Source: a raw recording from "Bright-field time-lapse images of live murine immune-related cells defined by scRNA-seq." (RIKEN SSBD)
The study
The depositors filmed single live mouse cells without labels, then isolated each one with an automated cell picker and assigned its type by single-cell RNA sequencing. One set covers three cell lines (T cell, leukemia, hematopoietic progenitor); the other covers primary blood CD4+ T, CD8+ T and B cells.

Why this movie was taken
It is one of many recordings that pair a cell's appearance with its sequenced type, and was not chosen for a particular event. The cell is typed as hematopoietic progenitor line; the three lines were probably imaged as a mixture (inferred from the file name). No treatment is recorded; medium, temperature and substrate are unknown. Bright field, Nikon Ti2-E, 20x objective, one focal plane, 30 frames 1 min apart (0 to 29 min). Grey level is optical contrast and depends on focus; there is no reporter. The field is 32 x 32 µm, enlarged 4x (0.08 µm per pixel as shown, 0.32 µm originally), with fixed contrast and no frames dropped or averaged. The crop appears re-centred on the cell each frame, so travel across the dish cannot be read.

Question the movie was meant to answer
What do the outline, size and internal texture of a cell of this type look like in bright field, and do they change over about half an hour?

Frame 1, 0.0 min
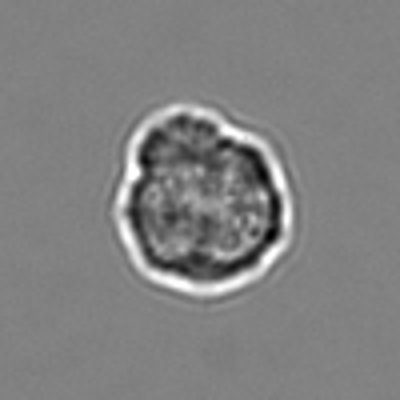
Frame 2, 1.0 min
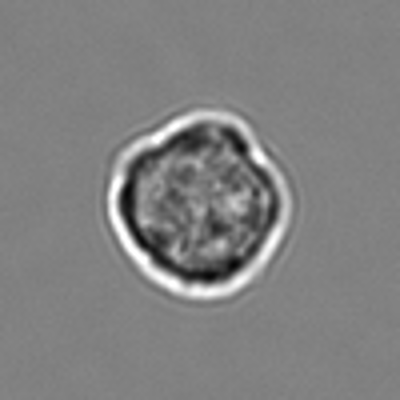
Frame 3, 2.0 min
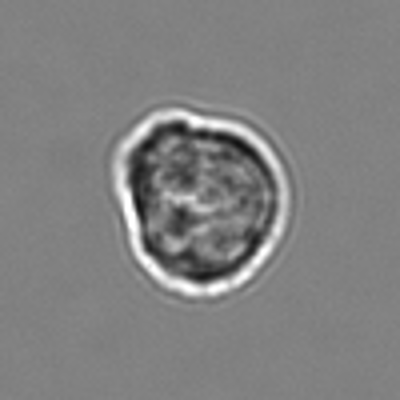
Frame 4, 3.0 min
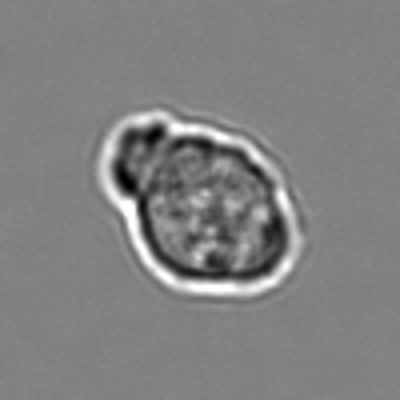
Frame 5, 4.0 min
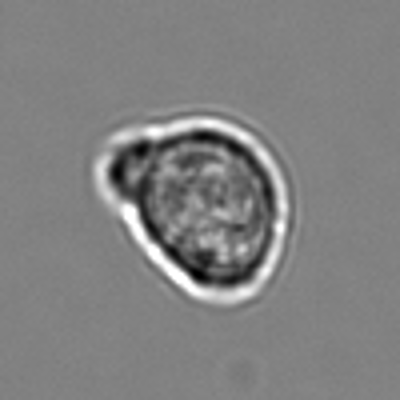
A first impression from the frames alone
Protrusions keep returning to one side for nearly half an hour, beneath minute-scale shape changes. Seen: the dominant bulge lies within about one quadrant of the field in nearly all frames with a clear bulge, from the first lobe through the 3-8 min knob, the 11-15 min knob, the 17-23 min knob, the 24-26 min cap and the last faint arc at 27-28 min. The veils at 16-23 min appear mostly opposite it. Known: in other leukocytes a uropod can mark a lasting rear. Inference: the cell may keep a polarity axis, or one weakly anchored cortical region, although its outline looks erratic. The notes stress sideways moves and an unsteady axis; they do not test this longer persistence. Randomly placed blebs would be expected to visit all sectors.

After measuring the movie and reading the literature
One-sided knob; late veils are a double exposure
In this one cell a knob stays on the upper-left side for up to 23 minutes, which is no more than a slowly drifting knob would often give, and the later 'veils', 'cap' and 'final arc' come from two images being added together, probably two views of the same cell.

The test that this claim needs came out against it or undecided: the direction of the bulge is not shown to be more clustered than a drifting knob would be. Markers, neighbours and rotation of the cell cannot be examined here.

What is seen, in one cell, is a knob on the upper-left side. Over 17 clean frames its automatic direction clusters at about 114 degrees, R = 0.86. By my own reading, including the sharper copy up to frame 24, it stays between 85 and 175 degrees. A random walk made from the cell's own minute-to-minute steps is as clustered with chance 0.25 over frames 1-24, and 0.07 to 0.68 over frames 1-17; one related measure, the automatic range, reaches 0.04. Allowing for reading error gives 0.13 and 0.45, and no significant pull to a fixed angle appears at any lag. With 22 steps the test is weak, so a fixed axis is not excluded. None of three sister cells keeps one side: one carries a knob that travels round the cell and two are nearly round. One leukemia cell keeps a side for much of its movie. Stable and wandering rears are known in T cells, and stable one-sided blebs in zebrafish progenitors. Nothing new is established.

The later half is a processing effect. From frame 18 a second outline brightens at lower right while the first fades to a 'cap' and then an 'arc'. Noise in the empty background falls to 0.71 of normal in frame 24 and recovers by frame 28, as when two independent exposures are averaged; synthetic equal blends give 0.71-0.75. The fall is equal at all spatial frequencies, as in the synthetic blends, whereas re-centring interpolation or blur removes mainly fine noise. The weight is graded from top to bottom. Noise and fringe estimates of the weight agree only roughly in frames 27-28. That two exposures were summed is shown. That they were overlapping tiles of a stitched image, blended linearly as stitching programs do, and that both show the same cell, is inferred; the record mentions neither, and the paper was not found.

A lamella, a tail or a second cell in one exposure would not quieten the background. The veils, cap and arc should be removed from the finding, and the period shortened from 28 to at most 23 minutes. The clear blend occurs in one of six movies examined; two others show slow noise drifts that I cannot explain. The practical use is a check: background noise may flag frames in which a cell has been imaged twice. Original tiles would settle it.

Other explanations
(a) Fixed polarity axis or weak cortical patch (about 18%). For: the returns, automatic P 0.04-0.07, lag-12 variance ratio 0.27. Against: that ratio has P = 0.17; hand-angle P 0.13-0.68; 0 of 3 sister cells keep a side; the last frames (28-30) are round. Too short a record to exclude it.

(b) Veil as lamella and cap as retracting tail (about 2%). For: looks like it in stills. Against: cannot quieten empty background.

(c) A second cell passing in one exposure (about 2%). For: two whole discs. Against: same noise argument. Two different cells in the two blended exposures (within explanation 1) is possible but only one cell is seen before and after.

(d) Sub-pixel re-centring, smoothing or defocus as the cause of the low noise (about 1%). Against: frequency-flat fall; gives no second outline.

(e) Temporal averaging of neighbouring frames rather than tile blending (about 10% as the source of the blend). For: also sums two exposures. Against: limited to 12 frames, weight graded vertically.

(f) Dish flow or tilted light: not testable; no neighbours in the crop.

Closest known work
Nearest for the knob: PMC2808253 (opened, passages). T cells normally have a stable rear uropod; with nocodazole, uropod-like protrusions are transient, with blebbing and frequent turning. Same: persistent versus wandering protrusion. Differs: T cells on ICAM-1 with CXCL12; markers. Left as new here: nothing established; one unlabelled progenitor-line cell.

PMC2794375 (opened, passages): flotillins asymmetric in hematopoietic cells including progenitors, and in the uropod. Differs: stained molecules, chemokine-driven shape.

PMC4328143 (opened, passages): zebrafish progenitors change from blebbing to a stable pear-like bleb, also in suspension without a gradient. Differs: species, LPA/serum.

Nearest for the artefact: PMC5504007 (opened, one passage): MIST applies linear or non-linear blending to tiles of a mosaic. Differs: the passage does not describe moving-cell ghosts. PMC11512480 (abstract only): misaligned stitching causes ghosting in electron microscopy. Left as new: only its occurrence in this file.

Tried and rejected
Lamella or second cell for the veils: first thought, dropped after the noise tests. Interpolation and blur as cause of low noise: tested and rejected. Automatic outlines after frame 18 include the ghost and are not used; frame 8 is wrong. Search for the same noise dip elsewhere: 0 of 5, only slow one-way drifts in two movies. Variance-ratio test for a fixed angle: no significant effect, low power with 22 steps, and treats the gap at frame 2 as one step. Noise-derived blend weights are ambiguous between w and 1-w and rough near 0.

